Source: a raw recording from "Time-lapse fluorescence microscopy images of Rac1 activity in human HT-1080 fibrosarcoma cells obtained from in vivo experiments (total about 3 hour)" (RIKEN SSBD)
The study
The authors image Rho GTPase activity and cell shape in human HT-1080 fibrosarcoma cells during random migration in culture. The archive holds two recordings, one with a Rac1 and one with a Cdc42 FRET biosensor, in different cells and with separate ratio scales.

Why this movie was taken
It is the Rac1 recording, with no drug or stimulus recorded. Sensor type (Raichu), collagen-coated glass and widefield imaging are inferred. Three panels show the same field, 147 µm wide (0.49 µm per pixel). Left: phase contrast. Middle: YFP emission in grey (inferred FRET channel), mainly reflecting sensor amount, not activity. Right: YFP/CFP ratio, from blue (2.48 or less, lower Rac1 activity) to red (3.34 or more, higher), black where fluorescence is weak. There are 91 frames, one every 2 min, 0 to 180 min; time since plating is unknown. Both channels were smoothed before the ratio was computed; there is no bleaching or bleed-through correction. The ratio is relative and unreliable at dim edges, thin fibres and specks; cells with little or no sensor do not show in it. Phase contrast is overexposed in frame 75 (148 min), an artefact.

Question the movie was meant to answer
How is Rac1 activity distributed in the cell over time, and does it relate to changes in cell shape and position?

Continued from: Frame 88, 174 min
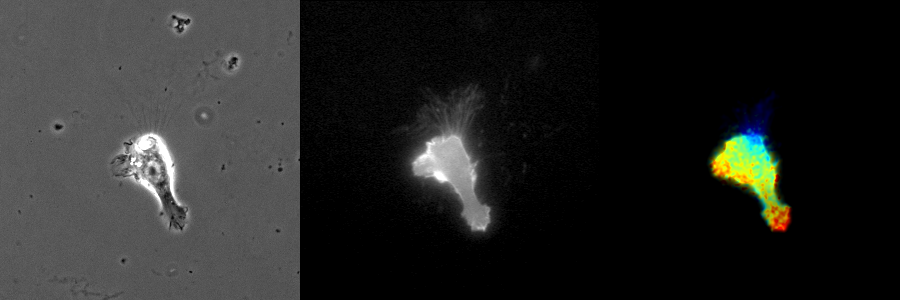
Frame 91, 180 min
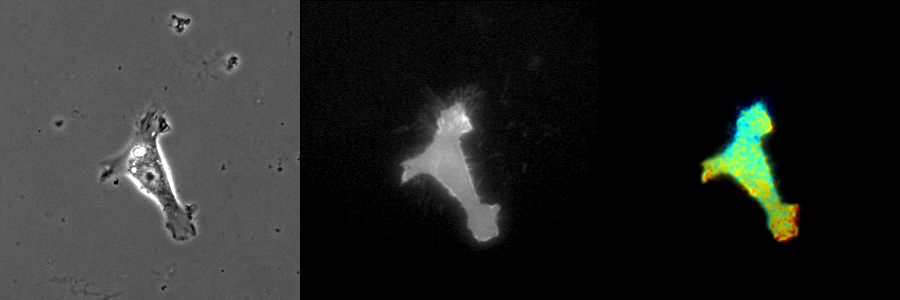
The cell rebuilt the end it had just withdrawn and finished the movie with three competing ends. The rounded rear advanced about 13 µm over its own retraction fibres, in steps of 3–6 µm. It ruffled at low-to-intermediate Rac1 by 176 min and became intermediate only at 178 min, when the whole cell's ratio was also up, so protrusion again began without strong activity.

The left front dropped from its peak by 176 min while its tip still moved outward about 3 µm, then tapered to a narrow arm. Its tip regained high-Rac1 patches by 178 min and stayed extended. The lower tip, the most persistent Rac1 site, advanced about 5 µm by 178 min, then stalled with its edge still active and ruffled.

Body-wide ratio fell by 176 min as the cell re-spread, but rose again by 178 min while spreading continued. Rounding or released tension therefore does not explain these whole-cell swings on its own, and the pattern within each frame remains the safer evidence.

Overall, Rac1 marks and probably sustains fronts; its loss often precedes collapse, but it neither always starts protrusion nor sets its speed.

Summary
This HT-1080 cell crawls by extending Rac1-active, ruffled lamellipodia and pulling in the ends that lose. Active Rac1 is known to drive branched actin assembly, while myosin, not measured here, probably powers the recoils.

At 0 min the cell was polarised, with high Rac1 at one margin and low Rac1 at the opposite end. It reversed by 12 min, again by 32 min, and snapped its rear in at 36–38 min. Short-lived fronts followed around a compact body (46 min), with further reversals by 62 and 72 min. Several lobes coexisted at 82 min, resolved into one long axis by 104 min, and gave way to two opposing fronts at 114 min. A new long axis formed by 146 min and turned left by 158 min. A lower high-Rac1 tip then persisted while other ends came and went, leaving three ends at 180 min.

Despite individual retractions of up to about 25 µm and a centroid path of about 270 µm, the centroid ended only about 12 µm from its start. Fronts formed readily, but polarity did not last.

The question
The movie answers this largely, for one cell. Rac1 activity is distributed in local zones, usually highest at spreading, ruffled margins and lowest at withdrawing ends (0, 46, 114, 148 min). Edge motion and local Rac1 are clearly related, but on average Rac1 follows. Activity just inside the edge correlates more strongly with edge movement over the previous 2 min (Spearman 0.59) than over the next 2 min (0.35). The whole-cell Rac1 gradient likewise points along the previous displacement better than the next (mean cosine 0.48 against 0.28; chance near 0). Averages from other HT-1080 cells with a Raichu-Rac1 sensor show the same order: protrusion and retraction precede activation and inactivation (PMC4669460).

At failing fronts, activity often dropped as the edge stalled and before the large collapse: 6–10, 56–60, 66–72, 118–122, 124–128, 140–148 and 170–174 min. Stall and loss share a 2-minute step, so which comes first is unknown. Protrusion began before strong Rac1 at 26–32, 56–60, 144 and 174–178 min, but Rac1 rose slightly before most widening at 160–166 min. Activity did not set speed: fronts stalled with high Rac1 at 146 and 178–180 min. Thin bright lines along one side of the cell are weak evidence, because resting edges facing that way also read high. One unperturbed cell shows association and order, not cause.

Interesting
1. New fronts repeatedly spread over fresh retraction fibres (28, 66, 152, 176–180 min). Fibres or leftover adhesions may guide protrusion back, helping explain the small net travel. The overlap is clear, but guidance is uncertain because a confined cell would re-cover old ground anyway. Cutting fibres with a laser and comparing respreading with uncut sides would test it.

2. Ratio rose across the body as the cell became compact (36–38, 170–174 min), so released tension might activate Rac1 globally. Over the movie, smaller spread area went with higher ratio (Spearman −0.44), but step-to-step changes in the two were unrelated (−0.05), and the ratio rose again at 176–178 min during spreading. Confidence is low: focus or unequal channel backgrounds could alter the ratio. A GTPase-insensitive control sensor, then acute myosin inhibition, would help separate these.

3. A phase-bright, vacuole-like cluster 6–7 µm across sits beside the nucleus whenever the cell is flat enough to see it (26–36 and 92–180 min). If it is one structure, it outlasts every front. Macropinosomes form from closing ruffles and, in immune cells, fragment as they mature (PMC9630563), so a single fresh macropinosome is unlikely. Lysosomal vacuoles or lipid are alternatives, and confidence in identity is low. Fluorescent dextran uptake with lipid and lysosome markers would distinguish them.

